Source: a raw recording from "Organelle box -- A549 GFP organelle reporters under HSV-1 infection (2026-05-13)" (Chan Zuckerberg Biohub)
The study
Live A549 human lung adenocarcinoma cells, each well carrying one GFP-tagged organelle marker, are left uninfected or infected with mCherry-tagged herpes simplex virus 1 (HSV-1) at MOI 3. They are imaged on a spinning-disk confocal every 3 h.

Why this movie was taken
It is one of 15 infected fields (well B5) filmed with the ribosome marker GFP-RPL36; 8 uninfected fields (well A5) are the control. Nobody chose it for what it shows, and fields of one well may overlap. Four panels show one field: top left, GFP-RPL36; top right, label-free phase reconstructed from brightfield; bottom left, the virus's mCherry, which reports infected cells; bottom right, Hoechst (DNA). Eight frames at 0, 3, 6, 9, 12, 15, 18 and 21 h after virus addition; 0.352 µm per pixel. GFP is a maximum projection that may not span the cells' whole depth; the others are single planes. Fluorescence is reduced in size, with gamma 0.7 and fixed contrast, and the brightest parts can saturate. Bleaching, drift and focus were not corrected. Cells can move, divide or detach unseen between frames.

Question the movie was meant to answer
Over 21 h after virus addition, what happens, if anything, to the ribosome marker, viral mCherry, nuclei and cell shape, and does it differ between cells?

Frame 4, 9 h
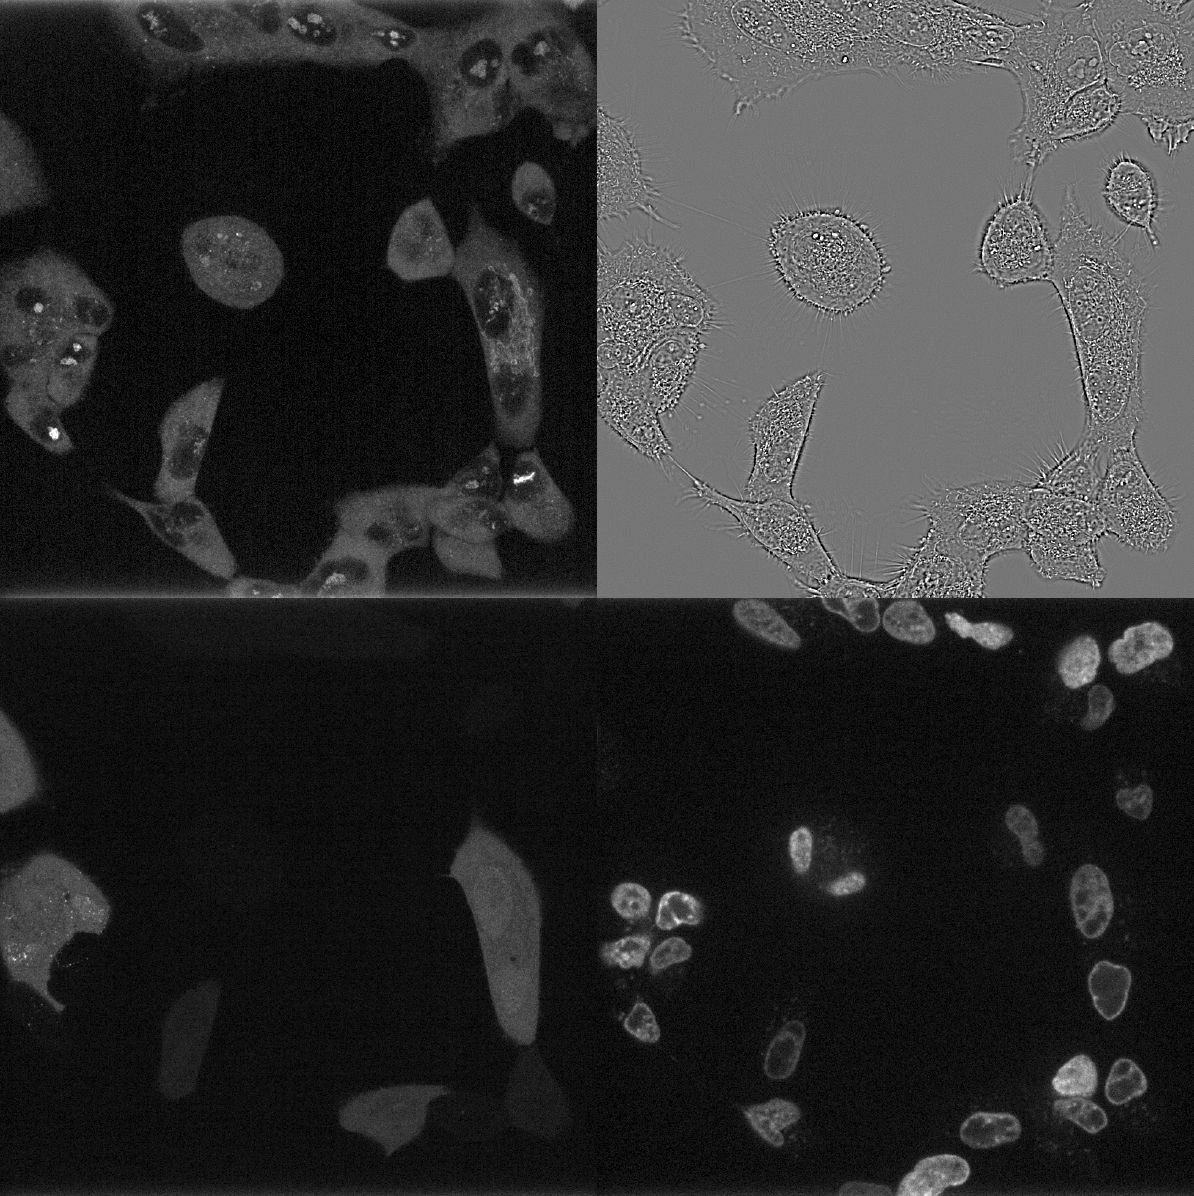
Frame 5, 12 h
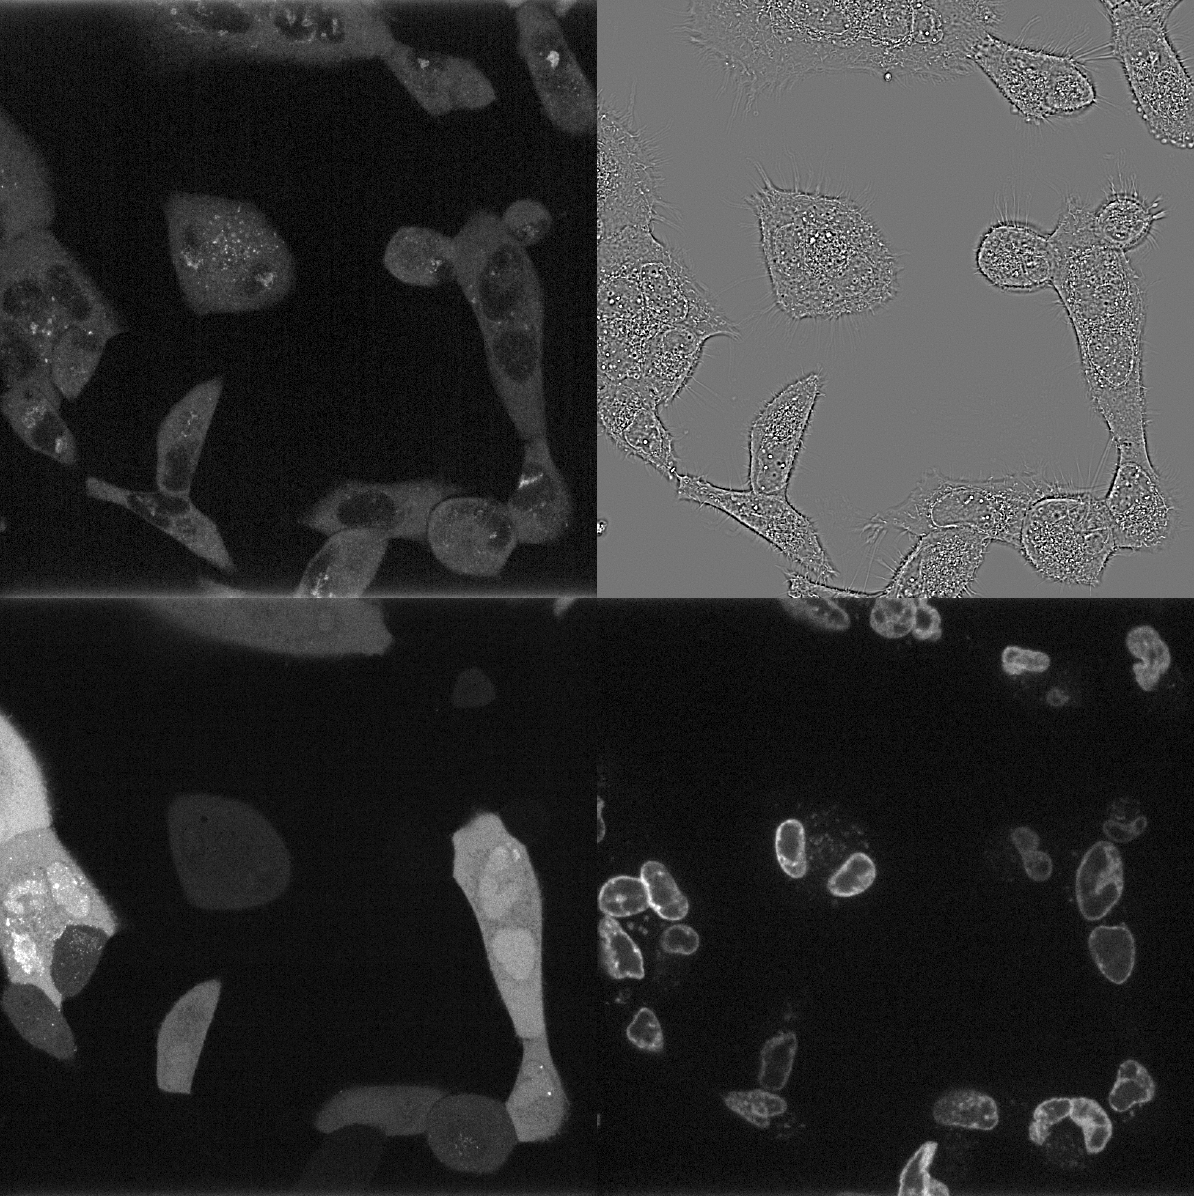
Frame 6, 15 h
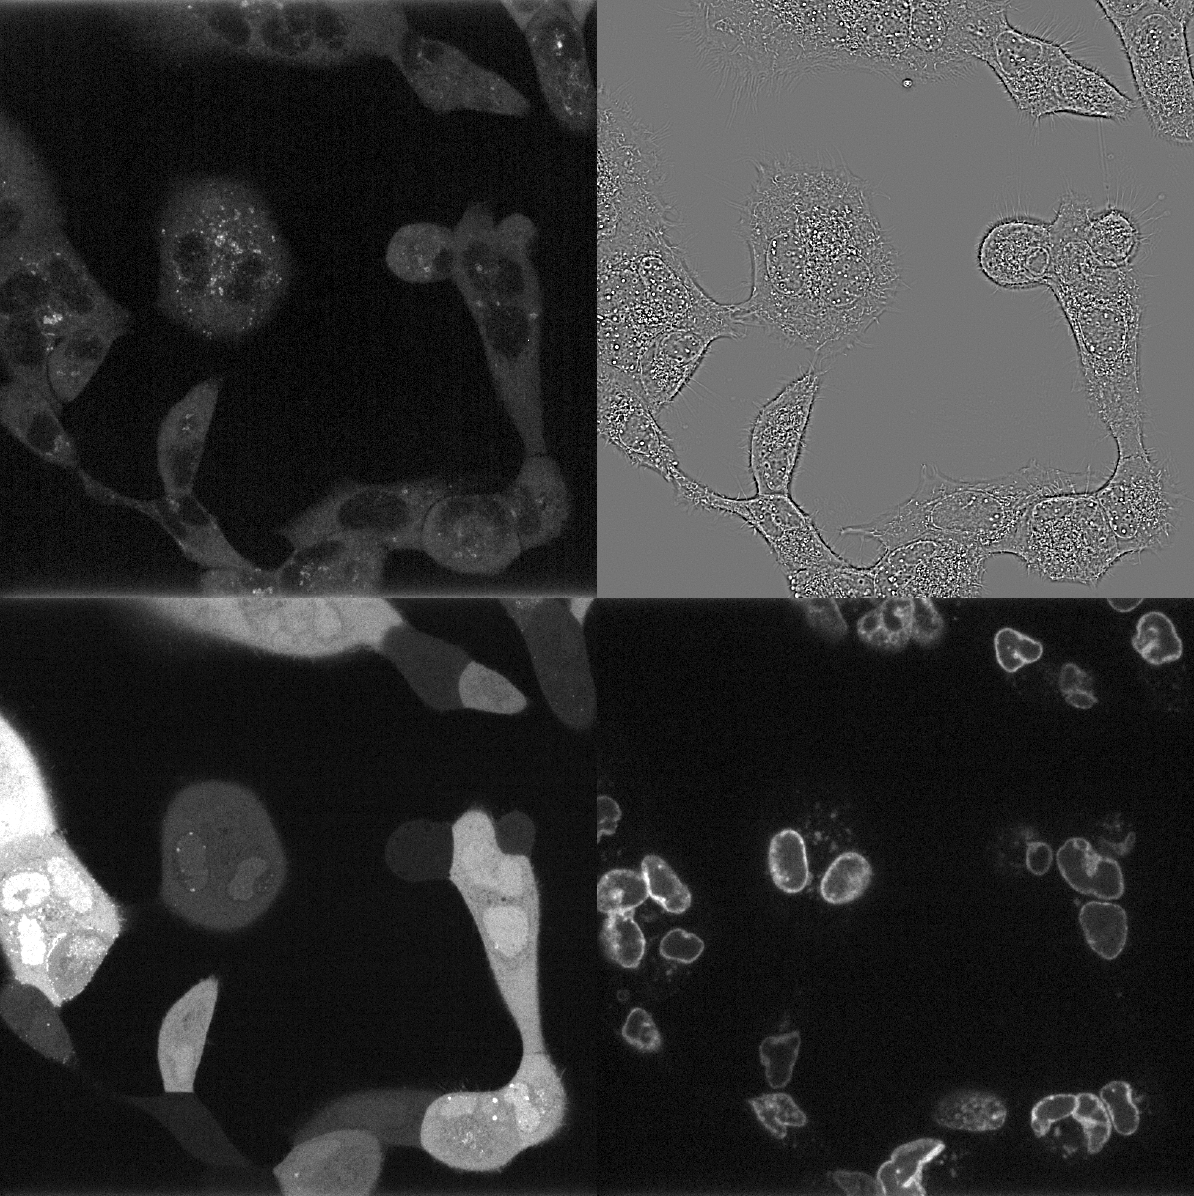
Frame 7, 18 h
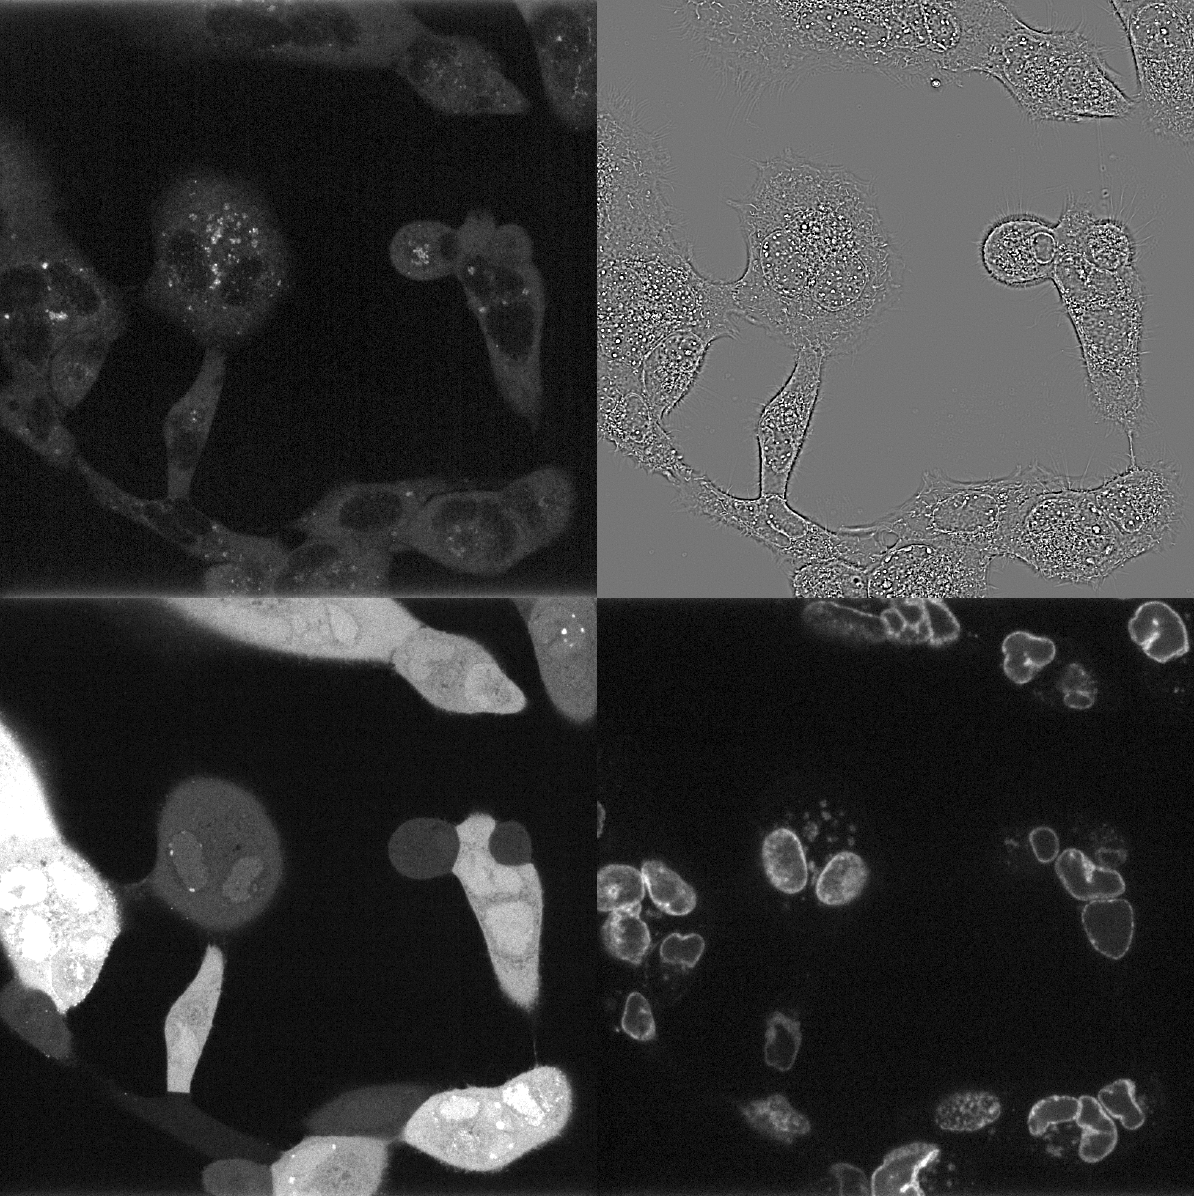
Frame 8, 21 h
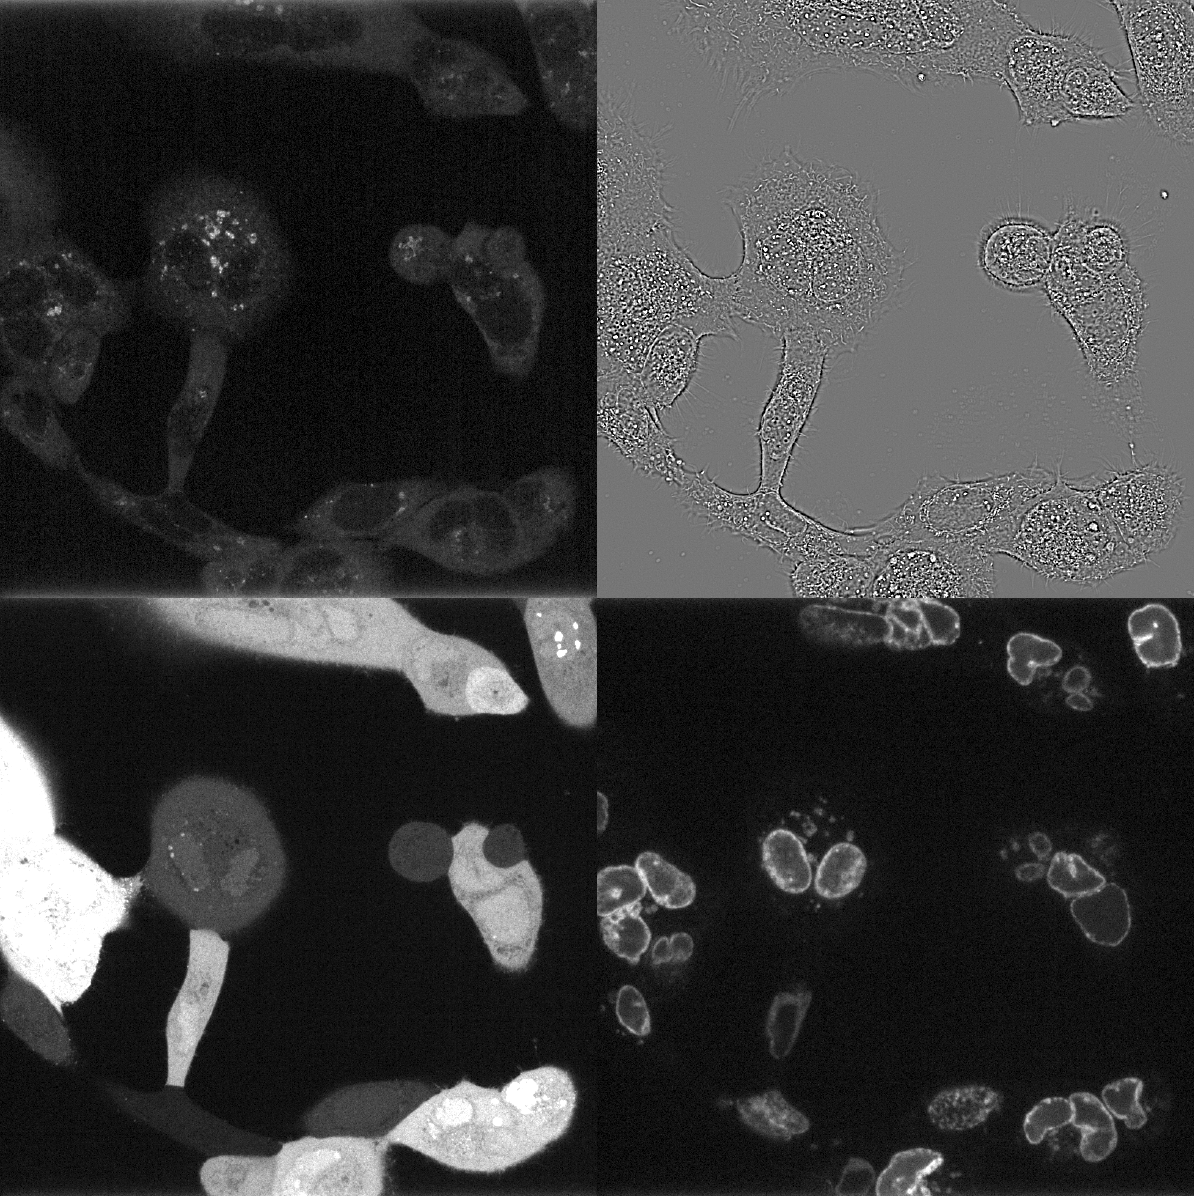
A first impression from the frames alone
Complete nuclear remodelling while viral mCherry stalls at a low level. Seen: by 15 h both nuclei of this cell have Hoechst rims, no bright nucleolar GFP-RPL36 and mCherry held in the nuclei, yet total mCherry roughly doubles from 12 to 15 h and then levels off far below the narrow cell and left patch it touches. Known: HSV-1 replication compartments displace chromatin and alter nucleoli. Inference: the nuclear programme and the amount of viral product are uncoupled here, for instance because genomes replicate but late expression or translation fails. The cell's low and falling ribosome marker makes limited translation one option. Dilution alone is a poor explanation because small cells also stall.

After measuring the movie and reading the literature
Giant infected cell is dim, not stalled
One very large, spread-out infected cell looks weakly infected, but added up over its area in a single optical plane it carries about as much viral red signal as the one narrow neighbour it can be compared with, and its altered nuclei look like those of other infected cells.

Herpes simplex virus pushes host chromatin against the nuclear envelope while its replication compartments grow. The first reader saw a huge binucleate cell in which this looked complete while viral mCherry stayed dim, and proposed that nuclear takeover and viral output had come apart.

What cannot be tested comes first. mCherry is one plane, so true totals and cell thickness are unknown; no stain separates genome replication from late expression or translation. Everything below compares one cell with one fully visible, unsaturated neighbour.

The nuclear half is right. Both nuclei have Hoechst rims by 12 h (rim/core 1.5; control 95th percentile 1.05). Nucleolar marker shrinks to crescents at 12 h and is gone at 15 h, when lobed mCherry bodies appear inside the nuclei.

The 'low total' half fails for the narrow cell. Mean mCherry is about a quarter of the narrow cell's, but area-summed signal is 1.02, 0.92 and 0.84 of it at 15, 18 and 21 h, whatever mask is used. The sum rises 3.3-fold from 12 to 15 h and still rises 13% in the last interval. The narrow cell slows too. A flat case at the left edge shows that a stall would be detected. The ribosome marker gives no support for failed translation: it is 0.85-0.96 of the narrow cell's, within a fall that uninfected controls do not show.

Evidence for the reader remains. The cell slows more in the last step (13% against 24%), and its sum per nucleus is only about 0.42 of the narrow cell's, which appears to have one nucleus.

The nuclei are not out of step with the population. Outside this cell, 25 of 33 late infected nuclei at the same mCherry exceed the control rim limit, against 54 of 62 bright ones. At 21 h, 9 of 15 low-mCherry nuclei in three other infected fields do, against 4 of 55 control nuclei. Two of these fields share cells and all are one well.

I first favoured dilution over a large cell. A test across 26 segmented regions at 15 h did not support it as a general rule: brightness is unrelated to area (Spearman 0.01). The same test places this cell at the 42nd percentile for brightness and 81st for summed signal, so at 15 h it is ordinary. Dilution, a later start and fewer expressing genomes all remain open.

Projection cannot create the mCherry or Hoechst result (single planes), but a single plane could misstate totals; gamma was undone.

No paper accompanies the data. The nearest opened, PMC5161387, already reports that mCherry levels differ between infected cells and keep their relative order; PMC6832731 describes the nuclear change. Little is left as new, and I score it low.

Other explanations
1. Lower output per nucleus, e.g. fewer expressing genomes or later start (about 40%; can coexist with an ordinary course). For: later and lower at 9 h; sum per nucleus about 0.42 of the narrow cell's; mCherry level correlates with number of replicating genomes in print. Against: whole-cell sum near parity; genome number untested.
2. True uncoupling, with genomes replicating but late expression or translation failing (about 5%). For: slower rise after 15 h with rims already present. Against: still rising, GFP-RPL36 like the neighbour's, rims common at similar mCherry. The reporter's promoter is not stated, so early and late expression cannot be separated.
3. Optical under-sampling of a thin flat cell (about 25% contribution). For: single plane, flattened cell. Against: mCherry is uniform from edge inward (.134, .147, .147, .140, .137 at 21 h).
4. Bleaching or saturation of mCherry: saturation is excluded for this cell and the narrow cell. Bleaching of mCherry cannot be tested because controls carry none; control GFP does not fall.

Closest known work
Nearest: PMC5161387 (passages opened): mCherry-expressing HSV-1 followed for 18 h in single cells; relative fluorescence is maintained through infection and correlates with the number of replicating genomes. Same: cells stay dim or bright relative to each other. Different: Vero and other cells, MOI 10-100 there, no nuclear rim measure. 
PMC10374626 (passages opened): no correlation of HSV-1 gene expression with cell size, using summed ICP27/ICP4. This would predict dimmer large cells; my 15 h data do not show that (area-summed signal rises with area, Spearman 0.60), with the caveat of rough masks and syncytia. 
PMC5676043 (passages opened): reporter lag, slope and final concentration vary widely between cells (CV 0.34-0.88). 
PMC6832731 (passages opened): chromatin is pushed to the nuclear rim as replication compartments enlarge, 6-11.5 h. 
PMC7948757 (passages opened): infection stages are heterogeneous within one culture. 
PMC12153267 (passages opened): threshold of late protein for progeny production. 
PMC3019417 (abstract only): nucleolar proteins redistribute in HSV-1 infection.
What is left as new: only the description of rims and reporter together in one giant live A549 cell.

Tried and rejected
A separate low-mCherry, high-rim class: rim rises gradually with local mCherry (Spearman 0.43), no separate group; limited by segmentation, focus and rings that can include neighbours (39 late nuclei have near-zero ring mCherry, 33% of them rimmed). Tracking kept 27 nuclei, 24 usable; percentiles are rough. Size test: did not support general dilution; 21 h masks split the giant cell, so its ranks there were discarded, and nucleus counts were unreliable (the giant cell scored 1), so its per-nucleus correlations were not used. Nuclear masks merged at 18 and 21 h, so nuclear/cytoplasmic ratios at those times were not used. 'rightcell', 'botmid' and 15 h 'roundR2' masks merged or changed and were not used. A small left-edge cell or cell pair stays at about .115 from 12 to 21 h: positive control that a flat plateau can be detected, although it is cut by the frame edge.

